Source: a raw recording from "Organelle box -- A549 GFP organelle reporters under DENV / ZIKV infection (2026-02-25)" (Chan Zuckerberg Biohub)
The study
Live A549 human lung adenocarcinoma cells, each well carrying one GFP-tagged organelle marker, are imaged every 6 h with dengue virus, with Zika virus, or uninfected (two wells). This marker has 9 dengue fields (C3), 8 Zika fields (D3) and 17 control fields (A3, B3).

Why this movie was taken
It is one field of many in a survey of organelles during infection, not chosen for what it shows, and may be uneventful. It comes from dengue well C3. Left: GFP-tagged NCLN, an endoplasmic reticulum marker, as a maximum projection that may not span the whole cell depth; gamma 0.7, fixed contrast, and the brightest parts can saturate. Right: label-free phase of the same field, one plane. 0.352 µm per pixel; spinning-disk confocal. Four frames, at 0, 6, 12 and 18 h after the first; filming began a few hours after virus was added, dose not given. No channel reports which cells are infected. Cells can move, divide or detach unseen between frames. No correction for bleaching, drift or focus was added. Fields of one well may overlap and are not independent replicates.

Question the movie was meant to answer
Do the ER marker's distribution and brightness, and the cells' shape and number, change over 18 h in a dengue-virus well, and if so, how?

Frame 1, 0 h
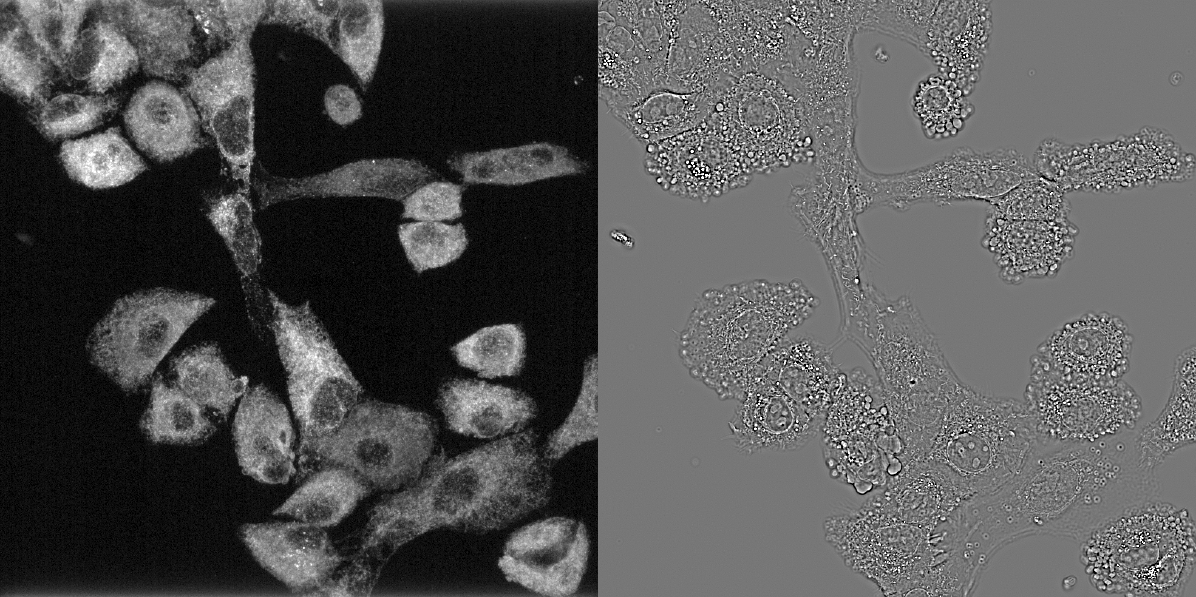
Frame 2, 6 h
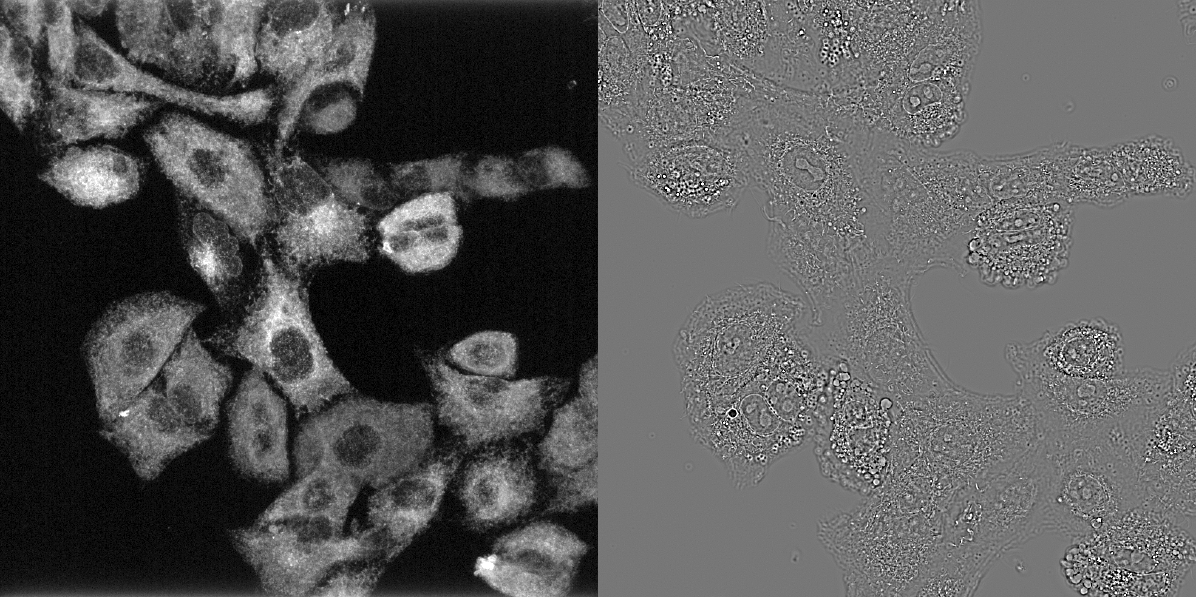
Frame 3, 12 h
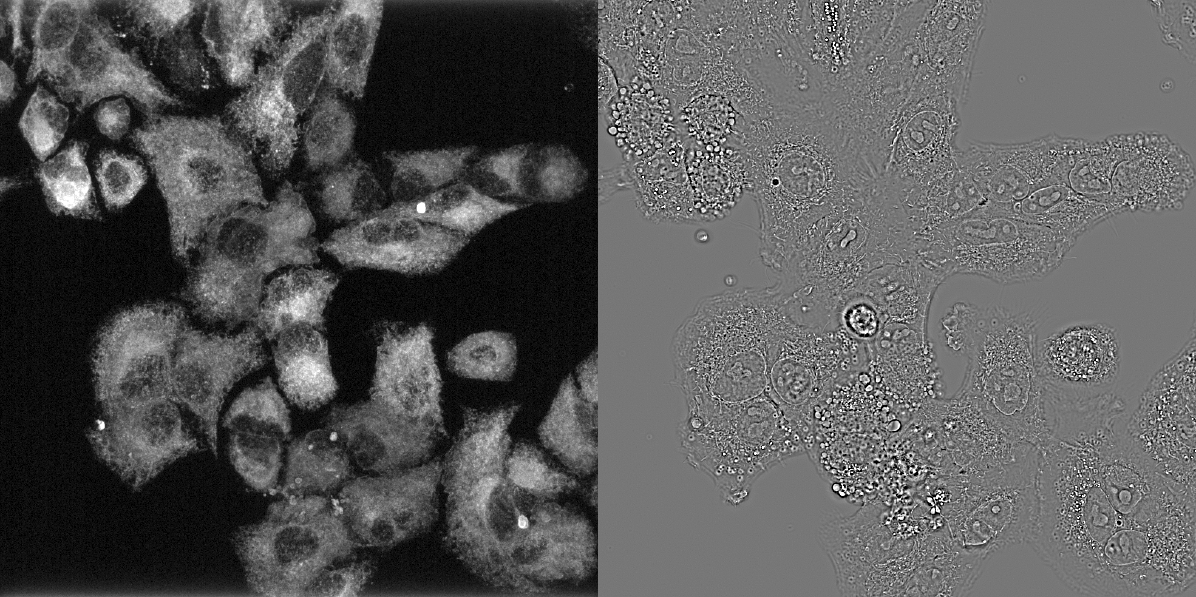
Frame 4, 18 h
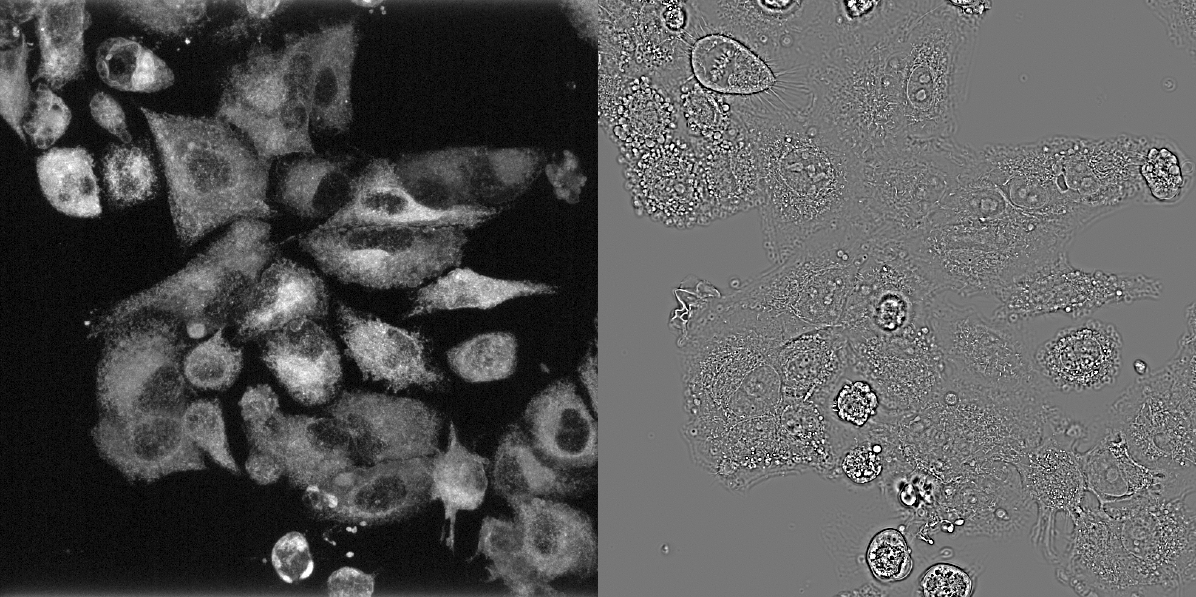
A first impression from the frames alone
New sharply bounded juxtanuclear NCLN patch in a flat cell. Seen: at 12 h this cell has only modestly raised signal beside its nucleus. At 18 h NCLN forms a dense patch with a definite border along one side of the nucleus, and the adjoining cell has a band. The cells are spread, so thickness alone explains it poorly. Known: flaviviruses gather ER into perinuclear replication compartments. Inference: the late timing fits such a compartment, but stacked or overlapping ER and clustering of the tagged protein also fit.

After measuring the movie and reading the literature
ER patches stand out beside nuclei during infection
In one flat cell of a dengue-exposed well, an endoplasmic reticulum patch already visible beside the nucleus at 12 h stood out much more by 18 h, mainly because the rest of the cell dimmed as it spread, and patches that contrast strongly with their surroundings were more common in the dengue and Zika fields examined than in two uninfected fields.

What decides this case cannot be done here: no channel shows infection, and there is no viral stain, z-stack or second ER marker. What follows is therefore about where an ER protein sits, not about virus.

In one of the two flat cells named, NCLN lies in a dense patch along the nucleus at 18 h, with an abrupt nuclear edge, one fairly sharp side and a graded outer edge. The contrast is real: the 95th percentile over the cell median rises from 1.71 to 2.59, and outlines moved by 4 px either way do not change that. But the patch is not new. At 12 h it has nearly the same peak brightness, and the area above a fixed level goes only from 82 to 90 µm². What changed is the rest of the cell, which dimmed as it spread from 663 to 822 µm²; spreading alone accounts for most of that. The second cell's band continues a lobe it already had.

I compared six movies. In shuffled crops, bounded juxtanuclear patches were scored in 0 of 142 candidates at 0 h and, at 18 h, in 15 of 111 dengue, 12 of 46 Zika and 4 of 79 control candidates. Zika exceeds control (p=0.001); dengue alone does not reach significance (p=0.08), and this movie's 4 of 42 is no higher than one control's 3 of 36. A measured contrast, with no debris filter, is alike at 0 h and higher at 18 h in dengue (2.80) and Zika (2.60) than in control (2.03), with all four infected fields above both controls. In dengue this comes more from a dimmer surround than a brighter patch, and it shrinks away from gaps between cells; there this movie's field does not exceed the controls. Regions within a well are not independent, and each virus has one well.

A virus-induced replication compartment remains the best explanation for this cell, at about 60%. The main rival, at about 30%, is ordinary central ER left standing out while the cell flattens. A maximum projection does not sum thickness, but focus and brightest-plane selection could exaggerate the patch.

The record has no paper. The phenomenon is established: PMC10754076 shows perinuclear ER compartments of 50-300 µm² in live Zika-infected cells and states the same for dengue, and PMC9640912 shows perinuclear ER signal rising in live dengue infection. What is left as new is small: NCLN in A549 cells. Staining the last time point for NS3 and dsRNA, with a second ER marker and blind scoring of all 34 fields, would settle it.

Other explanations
1. Ordinary central ER crowding that persists while the cell spreads and its rim thins: about 30% for this cell. For: bright area above a fixed level only 82 to 90 µm², spreading predicts most of the dimming, and 4/79 control candidates look similar. Against: total signal and patch brightness held while the cell spread, with a sharp side border; control contrast does not rise with time.
2. Infection-related ER stress or pre-death condensation without a replication compartment: about 7%. For: rounded and dying-looking cells at 18 h. Against: this cell is spread and not blebbing.
3. Tag clustering: about 2%. DENV_7 has bright granular cells already at 0 h, but they look unlike this smooth patch.
4. Overlapping neighbour: about 1%. No second outline or nucleus is seen at the patch, though the 18 h phase plane shows the cell's own nucleus poorly.
5. Group level, well or cell-shape effect: about 20%. For: one well per virus; contrast shrinks when regions near gaps are removed. Against: both virus wells agree, both control wells agree, no difference at 0 h.

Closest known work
PMC10754076 (opened in passages): nearest. Same: live imaging of flavivirus gathering ER into perinuclear main replication compartments of 50-300 µm², rising from 16 hpi in ZIKV; NS proteins and dsRNA present; text states DENV also replicates in them (Fig S2B-E; not viewed). Uninfected 'perinuclear similar regions' serve as its control. Differs: HeLa in the figures, RR-mNeonGreen, super-resolution, mainly ZIKV. Here there is no viral stain, and the marker is NCLN in A549.
PMC7708840 (opened in passages): ZIKV forms a dense dsRNA-rich crescent of central ER in fixed U87 cells at 48 h; mock cells also have brighter central ER.
PMC9640912 (opened in passages): live dengue infection of U2OS cells, perinuclear ER signal rises over about 20 h and correlates with infection, not in mock.
PMC11915877 (abstract only): JEV NS1 concentrates ER perinuclearly. PMC7505659 (abstract only): nicalin is part of a multipass translocon; no virus.
Left as new: only that NCLN, in A549, shows the pattern. Searches for NCLN with flavivirus found nothing relevant.

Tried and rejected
Area fraction above 1.8 times the local median: one DENV field (70 per mille) lies near a control (55). A solidity/contrast rule did not separate the groups (4.2 DENV, 5.4 ZIKV, 4.7 control per 100k px at 18 h); texture did not match the eye scores (AUC 0.53), contrast did (0.84). The debris filters of a check were chosen after seeing the data, so the test was rerun unfiltered and with other cuts. Peak over field median does not separate DENV (p=0.07) but does ZIKV (p=0.0007). Growth of the patch itself was claimed, then rejected by a fixed threshold. Eye scoring was shuffled and rotated but only partly blind: I had seen five of the six fields. Folders other9 and other10 appeared in a listing; I did not read them because the five permitted movies were used.
Projection, averaging, excerpting: a maximum projection does not add up thickness, but it takes the brightest plane, may miss part of the depth and can change with focus, so it could exaggerate a patch and conserved 'total' is not true protein content. Down-sizing and smoothing blur borders rather than sharpen them. Six of 34 fields were opened, and this cell was picked because it stood out.

